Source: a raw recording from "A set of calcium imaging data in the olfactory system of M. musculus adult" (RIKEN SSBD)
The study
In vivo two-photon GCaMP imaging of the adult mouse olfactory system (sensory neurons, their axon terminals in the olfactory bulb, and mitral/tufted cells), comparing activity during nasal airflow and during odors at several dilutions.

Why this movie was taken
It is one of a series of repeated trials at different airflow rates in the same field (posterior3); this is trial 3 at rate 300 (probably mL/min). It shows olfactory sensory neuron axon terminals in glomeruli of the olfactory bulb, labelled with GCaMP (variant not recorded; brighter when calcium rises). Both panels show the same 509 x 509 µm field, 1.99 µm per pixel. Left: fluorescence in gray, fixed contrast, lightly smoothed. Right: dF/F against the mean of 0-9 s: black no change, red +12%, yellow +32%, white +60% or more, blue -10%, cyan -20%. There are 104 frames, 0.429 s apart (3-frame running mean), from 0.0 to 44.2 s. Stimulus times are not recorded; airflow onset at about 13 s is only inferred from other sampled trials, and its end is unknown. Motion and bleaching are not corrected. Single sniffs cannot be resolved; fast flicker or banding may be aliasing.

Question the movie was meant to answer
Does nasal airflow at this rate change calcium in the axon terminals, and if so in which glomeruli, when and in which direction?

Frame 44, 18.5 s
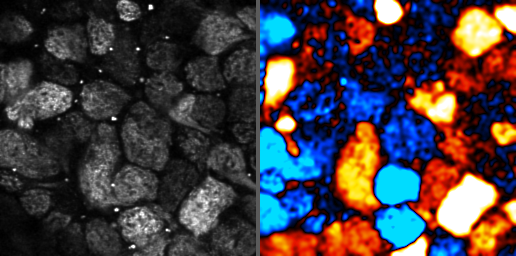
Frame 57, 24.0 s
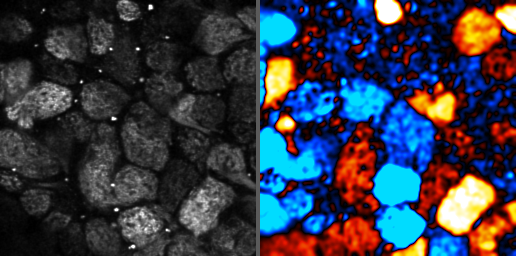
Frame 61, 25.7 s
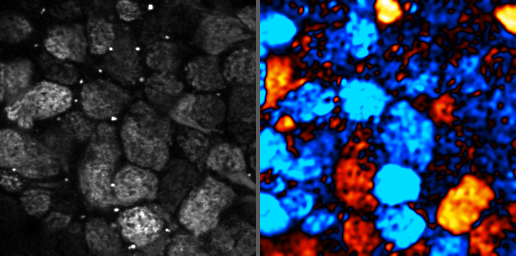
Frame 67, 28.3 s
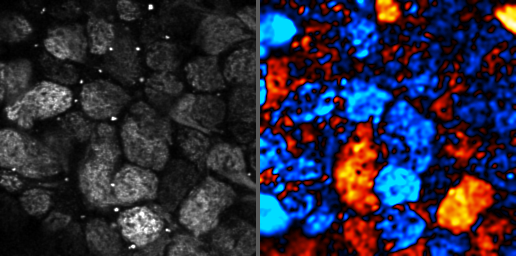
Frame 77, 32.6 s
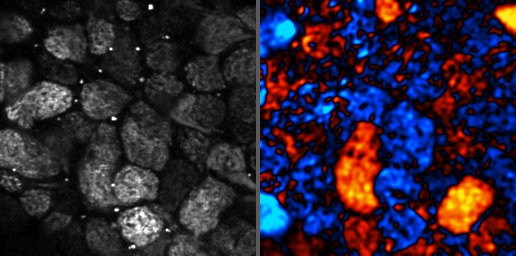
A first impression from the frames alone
The probable end of airflow lowers calcium in glomeruli already at or below rest, suggesting excitation masked by suppression. Seen: between 24.0 and 24.9 s, as excited glomeruli collapse, the upper-left-of-centre glomerulus goes from about baseline to clear suppression. The one above the elongated glomerulus drops to about the -20% limit, and the large central one deepens to its lowest level near 25 s. The bright round and lowest bright glomeruli do not visibly step further, but both are clipped. Inference: these channels probably received excitation and a slower suppression together, so a reading near zero late in the airflow was a balance rather than no response. Fast loss of drive at offset would then expose the slower suppression. This also offers a common account of the upper-left-of-centre undershoot and the elongated glomerulus's rebound. Spill-over of out-of-focus excited fluorescence that ends at offset is the main alternative.

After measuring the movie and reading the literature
Ending airflow uncovers hidden suppression in smell inputs
When strong airflow through the nose stops, three clusters of smell-nerve endings that looked unresponsive or only mildly suppressed drop further, and the same three are already suppressed during gentler airflow, suggesting that strong airflow excites and suppresses them at once.

The causal tests cannot be run here: there is no receptor block, no flow record, no second field, and only one movie each at rates 50 and 100.

Air flowing through the mouse nose raises calcium in some olfactory axon terminals and lowers it in others. The reported event is a further fall, as strong airflow apparently ends, in glomeruli that had seemed unresponsive or mildly suppressed.

The fall is real in two of three named glomeruli. Upper-left drops by 28-38 points and the one above the elongated glomerulus by 5-13, each in four of four rate-300 trials; the large central one is not secure. A third clear case lies right of centre (13-23 points, four of four). The strongly suppressed round and lowest glomeruli begin recovering at that moment. In a rough automatic survey 6 of 32 regions undershoot in at least three rate-300 trials, and none does at 50 or 100.

If excitation hides suppression, weak flow should uncover it. In all three clear cases it does: late in the flow, upper-left is at -22% at rate 50 and +2 to +10% at 300, right-of-centre at -16 and about 0, above-elongated at -41 and about -21. A model adding fast excitation to slow suppression, trained at 300, predicts the lower-flow movies with R2 of 0.48-0.83. A model with adaptation alone fits 300 as well but fails at lower flow.

Other results went against a general rule. The glomerulus at (206,74) undershoots without suppression at low flow, so adaptation may suffice there. Central and elongated do not follow the model, and low-flow suppression above the elongated one is deeper than predicted. The first reader's common account is therefore not upheld; the claim covers three glomeruli in one field.

Spill-over is unlikely for these three: seam subtraction leaves the steps, and the fall is even across each glomerulus. There is no projection; the running mean blurs timing by about a second but cannot create opposite or flow-dependent steps. Overlap in depth of two receptor types remains possible.

Mechanism is inference. Feedback summed over glomeruli fits poorly for the round and above-elongated ones, as deep or deeper at rate 50 with about twenty-fold less total excitation; receptor-level suppression or flushing of ambient odor would fit.

The nearest paper opened, PMC13116878, reports airflow-dependent basal activity that allows graded decreases. What remains is the unmasking at offset and the flow-dependent sign. The likely source paper, Iwata et al. 2017, could not be read.

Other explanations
(a) Spill-over of out-of-focus excited fluorescence: about 0.1 for the three, 0.4 for central. For: excited neighbours; in the small right-of-centre ROI early excitation and undershoot correlate across pixels (r=0.69). Against: seams around upper-left change by 0.24 units or less while it falls 14-19; seam subtraction leaves upper-left -33 to -43, above -3 to -12, right-of-centre -16 to -28; core equals rim for upper-left and above; both halves of right-of-centre fall alike. Central after subtraction is +3.9 to -4.1: inconclusive. Seams near the right-of-centre and central glomeruli do fall 0.3-1.5 units.
(b) Adaptation or after-hyperpolarisation starting from the glomerulus' own excitation: about 0.2 for the three, and the better reading for (206,74). For: equal fit within 300 trials. Against: fails to predict low-flow suppression; above-elongated has almost no early excitation (+2%). Adaptation that overshoots below rest during flow is not separable.
(c) Two receptor types overlapping in depth, one excited and one suppressed: about 0.15. 100% of upper-left pixels show both signs, but lateral co-location cannot exclude depth overlap.
(d) Motion, focus, blood-flow change, projection or averaging artefact: below 0.05. These are single-plane frames with no projection; the 3-frame running mean and blur spread timing over about 1 s and can mix edges, but cannot make opposite steps in adjacent glomeruli or a step that depends on flow rate. Baseline normalisation was checked with offset and gamma changes. Axial motion was not measured directly.
(e) Separate inhibition triggered by flow offset: about 0.1. It would have to match the suppression seen during low flow.

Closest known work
Nearest opened: PMC13116878 (keyword passages). Same: basal glomerular activity depends on airflow and slightly on ambient odor; it says airflow evokes OSN axon responses in about 50% of glomeruli (citing Carey 2009 and Iwata 2017) and that basal activity permits graded decreases. Left as new: suppression exposed at the end of strong airflow, and a net response whose sign depends on flow rate within a glomerulus.
PMC7335155 (passages). Same: OSN inputs combine opposing influences, also in somata, i.e. before the bulb. Different: odor mixtures at constant airflow.
PMC6768483 (passages). Same: graded air and vacuum flow, OSN glomeruli, mild dorsal suppression at intermediate pressure changes. Different: no such post-flow undershoot in the passages read.
PMC3027679 (passages). Rat nasal flow rate, mitral/tufted units and LFP, not OSN terminals.
PMC9352350 (passages): used for its reference list, which cites Inagaki et al. 2020 and Xu et al. 2020; neither was opened.
PMC4826873 (abstract opening only): odorants inhibit as well as excite mammalian receptor neurons. PMC5676773 (abstract opening only): odor-evoked inhibition of basal receptor activity in Drosophila OSNs.

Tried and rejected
Seam subtraction at weights 0.5 and 1.0: did not remove the main steps. Core-rim gradient expected of spill-over: not seen. One-template fits: rejected. Adaptation-only model: fits 300, fails at 50 and 100. Common account including the elongated glomerulus: failed. Central as a case of masking: fails at low flow. (206,74) as a case: no low-flow suppression. Automatic segmentation: merges some neighbours, so not used for individual claims. Negative-control ROIs (162,55), (130,60), (65,40): no consistent step. Gamma and offset changes: signs unchanged. Title searches for the source paper: not found.

